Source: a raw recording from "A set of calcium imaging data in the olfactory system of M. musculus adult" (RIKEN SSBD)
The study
In vivo two-photon GCaMP imaging of the adult mouse olfactory system, from sensory neurons to mitral/tufted (M/T) cells, comparing activity during nasal airflow (natural breathing, artificial sniffing or continuous flow) and during odors at several dilutions.

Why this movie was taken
It is one of a series with benzaldehyde or valeraldehyde under periodic or continuous airflow. This one is labelled valeraldehyde 1:100 with periodic airflow, one artificial sniff per 0.6 s; odor, dilution and airflow are inferred from file labels (airflow also from the series' signals). The target is M/T cells, probably dendrites in glomeruli (inferred); GCaMP variant not recorded. Both panels show the same 509 x 24 µm strip, 0.66 µm per pixel. Top: fluorescence in gray. Bottom: dF/F against the mean of 39-44 s; black no change, red +30%, yellow +80%, white +150% or more, blue -25%, cyan -50%. 395 frames, 0.106 s apart, each the mean of 3 scans, cover 39.0-80.8 s of an 81 s recording. Stimulus times are unknown. There is no motion or bleaching correction, so tissue shifts or bleaching can also appear as colour. The recording was not chosen for its content and may be uneventful.

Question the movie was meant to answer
Does M/T cell calcium change with the sniff cycle or with odor, and if so where in the strip, when and in which direction?

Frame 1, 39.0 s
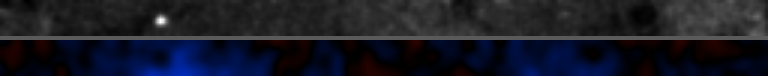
Mitral and tufted cells carry the olfactory bulb's output. Each normally sends one apical dendrite into a single glomerulus, where axons of sensory neurons sharing one odorant receptor excite it with glutamate, while periglomerular and granule cells inhibit it. GCaMP brightens as spiking and synaptic input raise calcium, so this strip, wide enough to cross several glomeruli, probably reports activity of dendritic tufts. Many sensory neurons also respond to the mechanical push of air, which is thought to entrain the bulb to breathing [PMC5906445], so each artificial sniff, every 0.6 s, may drive the bulb even without odor. Valeraldehyde should then add excitation in some glomeruli and perhaps inhibition in others.

At 39.0 s the dendrites look quiet. The neuropil is dim and diffuse, interrupted by a dark round gap, probably a blood vessel, and one compact, very bright body about 5-6 µm across that could be a small soma or a GCaMP-filled cell. Calcium signal around that body lies roughly 10-15% below the reference, with a weaker dip of about 5% in neuropil before the dark gap; elsewhere it is near zero. Because the reference averages about eight sniffs, these dips may be the trough between sniff-driven rises, but a single frame cannot separate that from noise or tissue movement. No odor response is evident yet.

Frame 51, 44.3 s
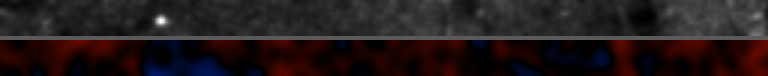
The M/T dendrites around the bright body appear to follow the sniff rhythm, their calcium swinging about a stable level with no sustained odor response. Neuropil beside that body sits below its mean at 39.0 and 40.8 s, rises roughly 11-13% at 39.8, 41.7 and 43.5 s, then falls below it again at 42.5 and, more weakly, 44.3 s. Folded onto a 0.6 s cycle, the three rises share nearly the same phase and the dips fall at others, which supports the earlier guess that the first dip was a trough.

A second patch, before the dark gap, largely rises and falls with it, by about 5%. Neuropil beyond the gap instead brightens at 42.5 s and dims at 43.5 s, because its dendrites peak about 0.13 s later in the cycle, perhaps because their glomerulus has different input timing or inhibition. Air-driven sensory input is the likely cause. The bright body shifts sideways by less than 0.1 µm with the sniff, so lateral movement is a poor explanation, though movement in depth could still contribute.

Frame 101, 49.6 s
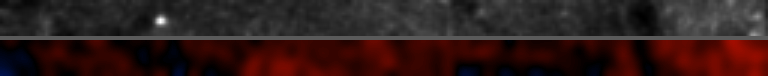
The M/T dendrites still appear to follow the artificial sniff, and the strip now divides more clearly into early and late zones. Neuropil beyond the dark gap and a broad stretch midway along the strip fall below their means together at 45.2, 47.0 and 48.8 s, then rise at 47.8 and 49.6 s, by about 8-13%. Folded onto 0.6 s, the dips share one phase and the rises come about 0.2 s later. Neuropil around the bright body has already left its trough at 45.2 s, but is low again at 46.1 s as the late zone rises, strengthening the case for a delay.

The glomeruli probably differ in when airflow excites their sensory axons or local inhibition releases them. Early and late zones swing by similar amounts, about 20-25% from trough to peak, so they differ in timing more than in strength. The bright body holds its place to within about half a micrometre, arguing against large sideways movement, though depth shifts remain possible. The return to below-mean calcium at 48.8 s shows no sustained odor response yet.

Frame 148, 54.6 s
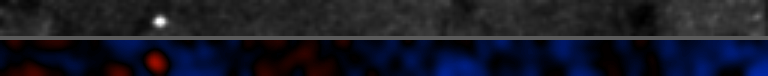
The M/T dendrites are still driven by the sniff cycle, but more of the strip now moves together. Calcium falls below its mean almost everywhere at 50.5 and 52.9 s, by roughly 15% beyond the dark gap at 52.9 s, and rises across most of the strip at 51.3 and 53.7 s. Folded onto 0.6 s, both dips share one phase and both rises come about 0.2 s later, which suggests a shared trough followed by a fast upswing, as expected if each air pulse excites many glomeruli at once. The zones therefore look less like opposites than the earlier notes implied. At 51.3 s neuropil around the bright body is raised about 12% while that beyond the gap is near baseline, so the latter probably just lags.

At 54.6 s the bright body itself reads about 10-20% up amid slightly lowered neuropil. The increase lies off its centre and the body has shifted by about half a micrometre, so movement may explain it better than firing. No sustained odor response has appeared.

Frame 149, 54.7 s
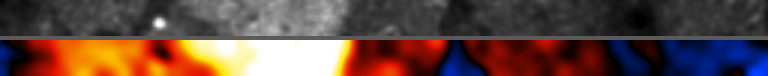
A strong response, probably to valeraldehyde, has begun in one group of M/T dendrites. Just past the bright body, neuropil near baseline at 54.6 s exceeds +150% one frame later, far beyond any sniff-linked swing so far. The strongest response spans roughly 100 µm and ends abruptly at its far edge, as expected if dendrites of one glomerulus fire together while their neighbours receive different receptor input. Neuropil before the bright body rises about 50-80%, perhaps a second, less strongly driven glomerulus.

A rise within about 0.1 s suggests a synchronous volley from sensory axons triggering a burst of M/T spikes. It begins near the usual trough, slightly before the normal upswing, so strong odor input may advance firing within the sniff. Dendrites midway along rise only modestly, and those beyond the dark gap stay below their mean; that could be their usual lag rather than inhibition. The bright body barely moves or brightens, arguing against tissue shift. Whether the response persists is not yet clear.

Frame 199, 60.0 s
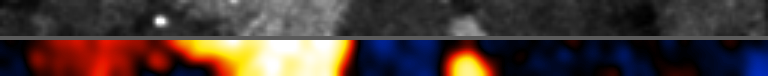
The M/T dendrites hold a localized response, probably to valeraldehyde, for over 5 s, with the sniff rhythm riding on it. The strongest group stays within the same sharp borders, exceeding +150% at 55.6, 57.4 and 59.2 s and easing to roughly +115-150% between; the patch before the bright body swings from about +105% to +20% each sniff, its peaks shrinking to about +85%. Each sniff probably renews receptor input before calcium and GCaMP have decayed.

Neighbouring dendrites respond mainly to the first odor sniff. Just outside the main group's far edge calcium jumps to about +50% at 54.9 s, then shrinks within two cycles to ordinary sniff-sized swings. The patch before the dark gap also rises about 27%, nearly misses the next sniff, then returns at +20-28%. Fast inhibition recruited by the first volley could curb both.

A third site, a dome about 25 µm across cut off by the strip's edge and perhaps the margin of another glomerulus, starts by 55.0 s, 0.3-0.4 s after the main group. It weakens from above +150% to about +100%, perhaps through adaptation or inhibition, and brightens when the others dim, peaking about 0.4 s later in the cycle.

Neuropil beyond the gap reaches about +15-19% at 55.1 and 55.6 s, favouring lag over inhibition at onset, then resumes its usual swings.

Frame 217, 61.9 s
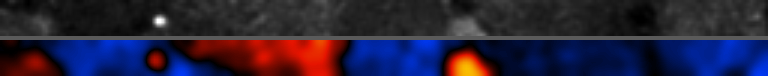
The main response is ending, probably because valeraldehyde has been switched off while the artificial sniffs continue. Dendrites past the bright body give one last strong burst, their tenth, above +150% at 60.3 s. Their calcium then falls without another upswing at 60.9 s, when the next is due, to about +60% at 61.0 s and +25% by 61.9 s on the group's far side. The patch before the bright body falls with a time constant near 0.2 s, against 0.5-0.7 s here, so GCaMP kinetics alone probably do not set the longer tail; higher residual calcium or lingering firing may. Beyond the dark gap, dendrites still rise at 61.0 and 61.6 s and dip at 61.3 and 61.9 s, so air-driven input persists.

Neuropil before the bright body drops from about +80% at 60.3 s to 5% below its mean at 61.0 s and about 13% below by 61.9 s, with almost no sniff-linked recovery. Dendrites outside the main group's far edge sink by a similar amount. This suggests suppression after the odor, perhaps by periglomerular inhibition or spike-driven hyperpolarization, or adapted sensory axons.

The dome still holds about +55% at 61.9 s, pulsing as it decays and outlasting the main group, which supports a separate glomerulus with slower input.

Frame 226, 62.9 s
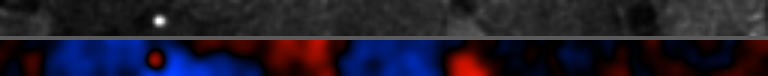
The dendrites near the odor-responsive sites have largely lost their sniff-linked rise, while those beyond the dark gap keep it. Around the bright body, before it and outside the main group's far edge, the swing shrinks to about a fifth of its pre-odor size. Beyond the gap it keeps most of its size: calcium climbs from about 13% below its mean at 61.9 s to 7% above it at 62.2 s, falls again by 62.6 s and recovers to near baseline by 62.8 s, one full sniff cycle, so air-driven input continues.

Neuropil around the bright body, before it and between the main group and the dome mostly stays roughly 10-15% low. This favors post-odor suppression, through local inhibition, spike-driven hyperpolarization or adapted sensory axons. A focus shift should not abolish the rhythm only around the sites that had responded, so it is a weaker explanation.

The main group's tail fades slowly to about +10% on the far side, and its side nearest the bright body dips below the mean. The dome falls from about +55% to +25%, with a rebound to about +35% at 62.6 s, when the far zone is lowest. That fits its later phase during the odor.

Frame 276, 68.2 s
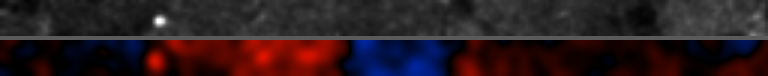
The main M/T group is regaining its sniff-linked calcium swings, after a few seconds of weak response following the probable odor offset. Its far side is near +3-4% at 63.7 and 65.5 s, then reaches about +18% at 66.4 and 68.2 s, with a dip between at 67.3 s. Followed cycle by cycle, the peaks climb steadily, from about +10% near 64 s to +24% at 67.0 s, while the troughs stay at or just above the mean, and the swing grows to roughly twice its pre-odor size. Neuropil around the bright body recovers too, its peaks rising from about 10% below the mean to 10% above it. Recovery from inhibition or from adapted sensory axons is likely; the larger swing on the far side may reflect a lasting gain in that glomerulus after strong odor drive.

Neuropil before the bright body also lifts, from about -14% to near its mean at the favorable phase. Dendrites between the main group and the dome stay roughly 8-15% low, swinging about a third as much as before the odor, so recovery is uneven. The dome's odor tail has gone by 67.3 s.

Beyond the dark gap, dendrites still cycle at nearly their earlier size. The bright body's off-centre rise persists, and it now sits about 0.8 µm from its starting position, so slight tissue drift may contribute to that increase.

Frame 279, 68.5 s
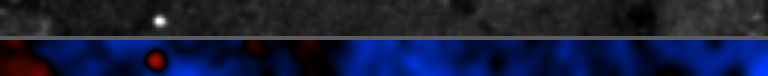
The M/T dendrites go through the falling half of one sniff cycle, showing that the rhythm has returned to the main group. Calcium on the group's far side drops from about +18% at 68.2 s to its mean by 68.5 s, and on the side nearest the bright body from +10% to about 7-10% below. The two sides fall together and at similar speed; the near side crosses its mean first because it starts lower. Beyond the dark gap, dendrites brighten slightly at 68.3 s before dimming to about -11%, supporting their lag of about 0.1 s.

This fall takes only about 0.3 s, faster than the tail after the probable odor offset, which again suggests that residual calcium or lingering firing rather than GCaMP unbinding alone prolonged that tail, although the indicator may also release calcium more slowly after a much larger rise.

Dendrites between the main group and the dome stay about 9-15% low even when their neighbours peak, but dip a little with the shared trough, consistent with continuing suppression that leaves a weak sniff response. The bright body's off-centre increase falls by about half during the cycle without disappearing, as expected if surrounding neuropil adds a sniff-linked part to a small lasting displacement.

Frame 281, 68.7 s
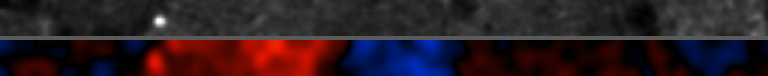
The next artificial sniff re-excites the main M/T group, completing the cycle that had just reached its trough. Calcium climbs from about its mean at 68.5 s to +22% by 68.7 s on the far side, and from 7-10% below to about +13% beside the bright body. Both sides rise together within one frame, by similar amounts, so the group receives the air-driven input nearly at once and the far side only looks ahead because it starts higher. Dendrites between the dome's site and the gap edge above their mean by 68.7 s, while those past the dark gap remain low, which again fits a lag of about 0.1 s.

The rise stops near the same sharp edge that bounded the odor response, so one glomerulus probably carries both airflow and odor input. Dendrites just outside that edge stay about 11-15% low, favouring local suppression or weak drive there. Such a sharp contrast is hard to produce by uniform tissue movement, though uneven depth shift is possible.

The bright body's off-centre increase also strengthens during this upswing; neighbouring neuropil or slight displacement could explain it.

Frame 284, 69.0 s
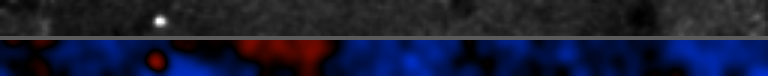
The M/T dendrites finish another sniff-driven swing, as calcium from this air pulse is cleared before the next arrives. The main group's far side holds its peak, roughly +22%, through 68.8 s and is still about +7% at 69.0 s. The side nearest the bright body starts to fall by 68.8 s and is below its mean by 69.0 s. Both sides lose a similar amount, so the far side differs mainly in a higher average level and a slightly later fall. It probably gets longer input or keeps more calcium after the odor. The two sides could belong to separate glomeruli, though uneven depth movement is possible.

Beyond the dark gap, dendrites reach only about their mean near 68.8 s, then fall to about -12% at 69.0 s, approaching the shared trough about one cycle after the last. Dendrites just outside the main group's far edge peak with the sniff but only from about 14% to 7% below their mean, so they follow it weakly from a lowered level, consistent with lasting suppression or baseline drift.

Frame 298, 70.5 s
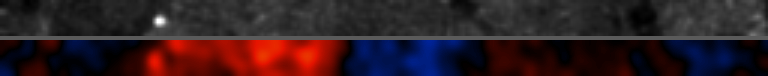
The main M/T group keeps following the sniff, with peaks that vary from cycle to cycle over a level that now returns to the mean between pulses. Calcium rises at 69.2, 70.0 and 70.5 s and is low at 69.0, 69.6 and 70.3 s, as expected for a 0.6 s rhythm. The far side's troughs lie at 0-2% above the mean, so little of its odor tail remains. Its peaks read about +19%, +15% and then +26% at 70.5 s, well above the pre-odor swings of about 5%. The last is probably a slightly larger air-driven response or a frame nearer the peak; one cycle does not establish a new odor response. Neuropil around the bright body has regained its pre-odor swing, peaking at about +17%, so recovering sensory axons or weakening inhibition probably continue to restore it.

Dendrites between the dome's site and the dark gap rise about 3-4% above their mean at 70.0 and 70.5 s, close to their usual sniff response. Those just outside the group's far edge remain about 7-9% low even at these peaks and 15% low between them, which fits local suppression or baseline drift better than missed peaks.

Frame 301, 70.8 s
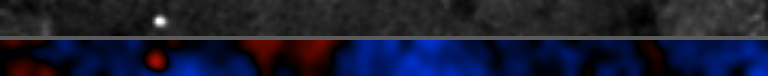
The larger sniff-driven rise in the main M/T group ends within one cycle, so it does not mark a new odor response. Calcium on the far side stays near +25% through 70.6 s, falls to about +14% by 70.7 s, and by 70.8 s persists only as a faint +5%, while the side nearest the bright body falls about 6-8% below its mean. This repeats the earlier difference between the two sides, so they probably differ consistently in input or in calcium clearance.

Beyond the dark gap, dendrites start low, peak at about +7% at 70.6 s and fall back to about -8% at 70.8 s, again lagging by about 0.1 s. Neuropil before the bright body also edges just above its mean at 70.6 s, suggesting its post-odor suppression is lifting.

Dendrites outside the main group's far edge stay low but deepen slightly into the shared trough, so they follow the sniff weakly from a lowered baseline. The bright body's off-centre increase halves but outlasts the surrounding calcium fall, favouring displacement for the part that remains.

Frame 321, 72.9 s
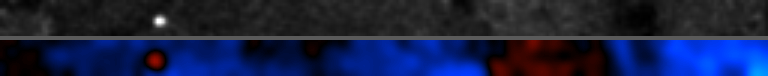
The M/T dendrites keep following the air pulses until about 72.6 s, and then the pattern breaks, probably because the airflow stops. Calcium in the main group rises to about +15% at 71.1 s, and it peaks for the last time near 72.3 s, followed about 0.1 s later by dendrites beyond the dark gap. At 71.9 s the group's far side stays raised near +19% while its near side has fallen to about +5%, repeating the usual order of decline.

At 72.9 s, three cycles after the 71.1 s peak, the main group should be high but is 5-12% below its mean. Dendrites beyond the gap, which normally turn upward at this point, keep falling to about -25%, deeper than any earlier trough, while those between the dome's site and the gap have begun to rise, to about +5%. Loss of air-driven excitation could lower the first site and release the second from inhibition. The bright body moves less than 0.1 µm and the gap keeps its edges, looking broader only because the neuropil beside it dims, so a tissue shift is an unlikely cause. One missed sniff cannot yet establish a lasting stop, and there is no sign of a new odor response.

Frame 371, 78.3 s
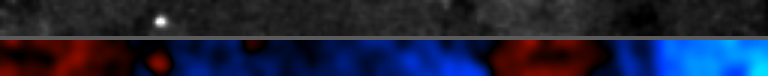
The M/T dendrites have lost their sniff rhythm, probably because the air pulses stopped near 72.7 s. The main group stays about 4-8% below its mean in every frame after, with no peak at any phase. The break is therefore lasting rather than one mistimed sniff.

Beyond the dark gap, calcium signal decays smoothly, with a time constant of about 0.35 s, to 33-35% below its mean and stays there, as expected if airflow had supplied tonic drive. Dendrites between the dome's site and the gap instead climb over nearly a second to about +20% at 73.8 s, then fade to roughly +9% by 78.3 s. Neuropil before the bright body moves from below its mean to about +10% by 74.3 s and weakens only slightly.

A second valeraldehyde response is unlikely, since the strongest odor group is silent. Release from airflow-driven inhibition could raise these sites; in other work, inhaling clean air alone can suppress some M/T cells [PMC6597857]. A tissue shift fits poorly: the changes develop gradually while the bright body and the gap's edges stay put, and a repeat recording shows the same sites changing in the same directions at the same time. With continuous airflow in another recording, the zone beyond the gap also dims at this time, which points to airflow ending.

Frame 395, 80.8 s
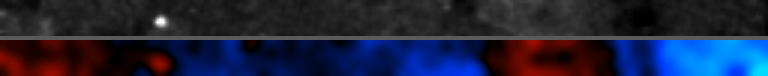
The M/T dendrites have settled into a steady, non-rhythmic state, which strengthens the case that the artificial sniffs stopped near 72.7 s. These frames sample the whole 0.6 s cycle, yet the main odor group stays slightly below its mean and neuropil beyond the dark gap stays about 35% low, so missed peaks cannot explain the silence. Flicker before the bright body does not follow sniff phase.

Calcium between the dome's site and the gap has nearly stopped fading and holds near +8%, and neuropil before the bright body holds near +6%. Lost tonic airflow drive probably lowers some glomeruli and disinhibition may raise others; a steady pattern is what constant, air-free input would leave. A tissue shift is a weaker explanation, because the bright body has drifted back sideways to almost its original position while the pattern persists, although a small depth change cannot be excluded. Bleaching alone cannot raise signal.

Overall, airflow probably drove widespread cycling, while the one strong, probably valeraldehyde response was confined to a few sites from 54.7 to about 61 s and was followed by suppression around them; whether inhibition or sensory adaptation caused that suppression remains uncertain.

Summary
Sensory axons excite mitral/tufted (M/T) dendrites in glomeruli, local interneurons inhibit them, and GCaMP reports the resulting calcium. Percentages are regional averages and understate true changes, because detector offset is included. From 39 to 54.6 s, calcium rose and fell across the strip with the 0.6 s artificial sniff, mostly 5-13% either side of the mean, with dendrites beyond the dark gap lagging those around the bright body by about 0.13 s. At 54.7 s a group past that body exceeded +150% within one frame, probably driven by valeraldehyde. Neuropil before the body rose to about +105% each sniff, neighbours outside the group's far edge burst briefly to +50%, and a small dome joined by 55.0-55.1 s. The rhythm rode on this response for ten sniffs. After about 60.6 s calcium decayed over roughly a second in the main group and more slowly in the dome, while nearby neuropil fell 10-15% below its mean and nearly lost its rhythm. Swings returned around the bright body and main group by 66-68 s, reaching +26% at 70.5 s. After about 72.7 s the rhythm stopped, probably with the airflow; the zone beyond the gap sank about 35% while two other sites rose.

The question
Largely yes. A localized calcium increase, probably odor-evoked, is clear: the main group is quiet at 54.6 s, exceeds +150% at 54.7 s with a sharp far border, and stays high to about 61 s, and a repeat recording shows the same map. Sniff-linked change is also clear: the period is 0.600 s, it stops after 72.7 s, and a continuous-airflow recording of this series lacks it before odor. Sniff-locked sideways movement is under 0.1 µm, so lateral motion explains little, though depth motion is not measured. Decreases are smaller but reproducible: 10-15% near the responsive sites after odor, and about 35% beyond the gap when the rhythm stops. Both recur at the same sites in the repeat, which favors physiology over drift. Whether inhibition or lost sensory drive causes them is not shown. Without stimulus times, odor and airflow remain inferred causes.

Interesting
1. Dendrites just outside the main group's sharp edge burst to +50% at 54.9 s, shrink within two sniffs, then stay 7-15% low after the odor with about a third of their earlier sniff swing. This could be lateral inhibition between glomeruli or adapted input. Confidence is moderate for the decrease and low for its cause; imaging sensory axons alongside, then blocking GABA receptors locally, would test it.

2. Sites differ in timing: dendrites beyond the gap lag by about 0.13 s, and the dome starts 0.3-0.4 s late, peaks about 0.4 s later in the sniff than the main group during odor, and outlasts it. Receptor-specific input or local inhibition could set this. Confidence is high for the lag, which repeats, and lower for its cause; faster imaging of sensory axons and M/T dendrites, aligned to recorded airflow, would test it.

3. The main group nearly loses its sniff rhythm after the odor and regains it within several seconds, its far side then swinging about twice as much as before odor, while dendrites beyond the gap keep cycling. When airflow stops, that zone dims but the patch before the gap rises to +20% and fades. Adapted axons, local inhibition and release from it could explain these. Confidence is moderate for the pattern; imaging the axons and varying odor and airflow duration would separate the causes.

